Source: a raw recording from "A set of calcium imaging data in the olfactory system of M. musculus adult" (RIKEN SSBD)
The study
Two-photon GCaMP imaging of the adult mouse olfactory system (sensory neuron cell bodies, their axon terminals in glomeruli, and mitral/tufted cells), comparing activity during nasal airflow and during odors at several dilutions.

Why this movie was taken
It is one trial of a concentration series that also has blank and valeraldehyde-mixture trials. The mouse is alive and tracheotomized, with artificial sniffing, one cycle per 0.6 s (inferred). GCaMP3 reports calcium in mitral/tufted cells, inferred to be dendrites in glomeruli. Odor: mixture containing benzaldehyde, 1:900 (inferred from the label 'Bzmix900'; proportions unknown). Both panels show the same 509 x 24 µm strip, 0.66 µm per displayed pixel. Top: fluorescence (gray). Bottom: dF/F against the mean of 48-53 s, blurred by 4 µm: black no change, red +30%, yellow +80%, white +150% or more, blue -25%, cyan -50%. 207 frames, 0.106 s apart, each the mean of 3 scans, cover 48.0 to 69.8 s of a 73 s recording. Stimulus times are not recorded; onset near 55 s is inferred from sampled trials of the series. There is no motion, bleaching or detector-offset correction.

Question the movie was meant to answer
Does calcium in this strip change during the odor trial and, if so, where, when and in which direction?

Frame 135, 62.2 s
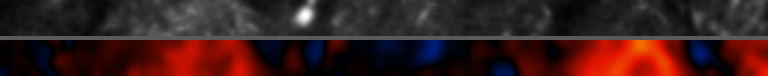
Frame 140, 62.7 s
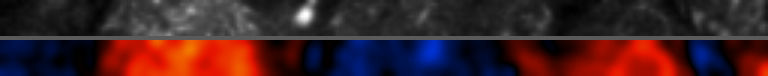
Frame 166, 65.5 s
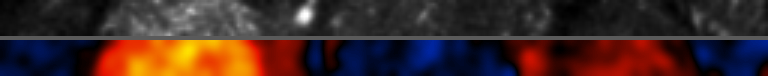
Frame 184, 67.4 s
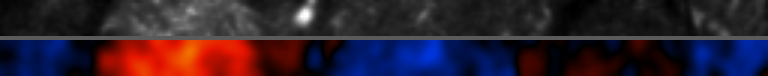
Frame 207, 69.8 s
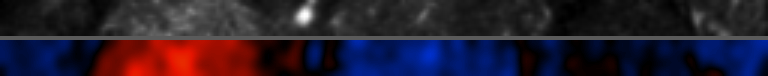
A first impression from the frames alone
A second excitation builds slowly, sniff by sniff, after the apparent end of the stimulus. Frames: calcium clears to near baseline between sniffs by 61.3-62.0 s, then grows over about four inhalations from 62.3 s to about +80% at 64.6 s and is still raised at 69.8 s. The first response needed only a few tenths of a second to become strong. The notes report no such phase in the one no-odor trial. Established knowledge: strong odor can adapt sensory neurons or push them into depolarization block, and mitral/tufted cells can show off-responses. Inference: the slow build fits sensory input recovering as odor falls, or gradual release from feedback inhibition, better than a fast rebound spike burst. Lingering or re-entering odor is the main alternative.

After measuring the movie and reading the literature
Smell-quieted glomerulus becomes active again after odor
In one odor-processing unit of one mouse's olfactory bulb, activity rose with odor, faded while the odor was probably still there, and built up again over several sniffs afterwards; this was clear in two of five trials, weak in one, and absent in the weakest-odor and no-odor trials.

The deciding tests are missing: there is no odor measurement and no imaging of sensory axons. What follows separates the signal, which is firm, from its cause, which is not.

A glomerulus gathers input from sensory neurons bearing one receptor. In the first glomerulus of this strip, mitral/tufted calcium rises to +115%, falls to +11% at 62.0 s, then climbs to +66% at 64.7 s over four to five sniffs. Baseline SD is 1.4%. Registration leaves the trace unchanged and drift is at most 0.69 um. Frame averaging and blur slow edges but cannot make a rise lasting seconds. The first reader's observation stands.

It repeats clearly in one of four other movies, valeraldehyde 1:900 (+23 to +60%). At 1:100 it is weak (-1 to +24%), and about half of that rise is shared by the middle strip. It is absent at 1:8100 and in the blank. The blank itself responds by +45%, so it is not clean.

Strong odor may have quieted this glomerulus until residual odor fell. At 60.8-61.4 s it keeps 2% of its peak at valeraldehyde 1:100 and 12% in benzaldehyde 1:900, against 46% at 1:8100. The second glomerulus stays raised to 69.5 s in three of three valeraldehyde trials. But several measurements go against a simple version. Valeraldehyde 1:900 keeps 40%, almost the same as 1:8100, yet only 1:900 returns. The second glomerulus is higher late at 1:8100 than at 1:900. In the benzaldehyde movie it falls to zero, so residual odor there is not shown. The timing within each sniff returns near baseline timing, so it does not distinguish weak odor from amplified airflow-locked activity; I withdraw that argument. Dilution is confounded with file order. I put residual odor plus recovery at about 50%, and release from inhibition or rebound at 25%.

A re-entering odor pulse is less likely, about 15%: in the benzaldehyde trial the second glomerulus, left and far-right patches fall while this one rises. A flow event remains possible, because the second glomerulus dips and partly recovers around 62-64 s in three of three valeraldehyde trials.

The nearest paper opened, PMC13066794, reports OFF excitation in mouse mitral/tufted glomeruli, mostly distinct from those active during odor, at fixed concentrations. Left as new is one glomerulus that is on, fades and comes on again, absent at the weakest odor. That is one mouse, one glomerulus plus a small patch, with one trial per condition. The source paper was not found; its Figure 6 or S6 may plot this trial. The signal is real; the mechanism is open.

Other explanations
1. Release from inhibition or offset rebound without residual odor, about 25%. For: mouse glomerular OFF excitation is published (PMC13066794), the second-phase sniff timing is close to baseline, and G2 shows no residual drive in the benzaldehyde trial by 69 s. Against: the lasting G2 signal in valeraldehyde trials; absence at 1:8100.
2. Re-entering odor or a flow event at 62-64 s, about 15%. For: G2 dips near 62 s and partly recovers in 3 of 3 valeraldehyde trials. Against: in benzaldehyde G2, left and far right fall as G1 rises; at 1:8100 G2 recovers and G1 does not.
3. Mixture components clearing at different rates and lifting receptor antagonism, about 9%; composition unknown, not testable here.
4. Motion, focus, bleaching or averaging, about 1% for this movie; larger for the weak 1:100 case, where a shared rise or focal drift may contribute.

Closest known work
Nearest opened: PMC13066794 (passages read), mitral/tufted dendrites in mouse glomeruli, PID-checked offset. Same: compartment and lasting post-odor excitation, including rebound after suppression. Differs: ON and OFF ensembles nearly mutually exclusive; single odors at fixed concentration, with mixtures and concentration named as untested. Left as new: one glomerulus that is ON, fades, then ON again in mixture trials, and not at the highest dilution.
PMC3578271 (passages read): OFF juxtaglomerular cells, distinct from ON cells.
PMC6397952 (passages read): mitral/tufted spikes report falling concentration within a sniff; faster.
PMC6045664 (passages read): sodium-channel inactivation proposed to limit sensory output at high odor; no late phase in the passages read.
PMC8059884 (passages read): adapting or suppressed glutamate input, dependent on concentration; also slow returns to baseline after offset, not a second rise.
PMC4672005 and PMC5517565 (passages read): concentration and adaptation; nothing on a second phase in the passages returned.
PMC4585128 (abstract only, a check, not opened): habituation attributed to peripheral input.
Leads from memory, not found by searches 12, 13, 25: depolarization block in fly larval sensory neurons; peripheral adaptation at high concentration.

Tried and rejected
Sniff phase as evidence for weak residual odor: withdrawn, because the second phase is also close to baseline phase. Delay graded by concentration: narrowed to one pair. Valeraldehyde 1:100 as a full repeat: narrowed to weak, as about half its rise is shared with the middle strip. Fade strictly graded by dilution: narrowed, as 1:900, 1:8100 and blank keep similar fractions. Grey-panel dF/F gives larger values (+129%), presumably a display black level. Motion and saturation rejected for this movie. Blank as a clean control rejected. The displayed frames average 3 scans and blur by 4 um, and my curves average one sniff: these soften edges and lengthen rises, but cannot create a rise lasting seconds, which is also present in unsmoothed sniff maxima. The excerpt ends at 69.8 s, so the end of the second phase is not seen.

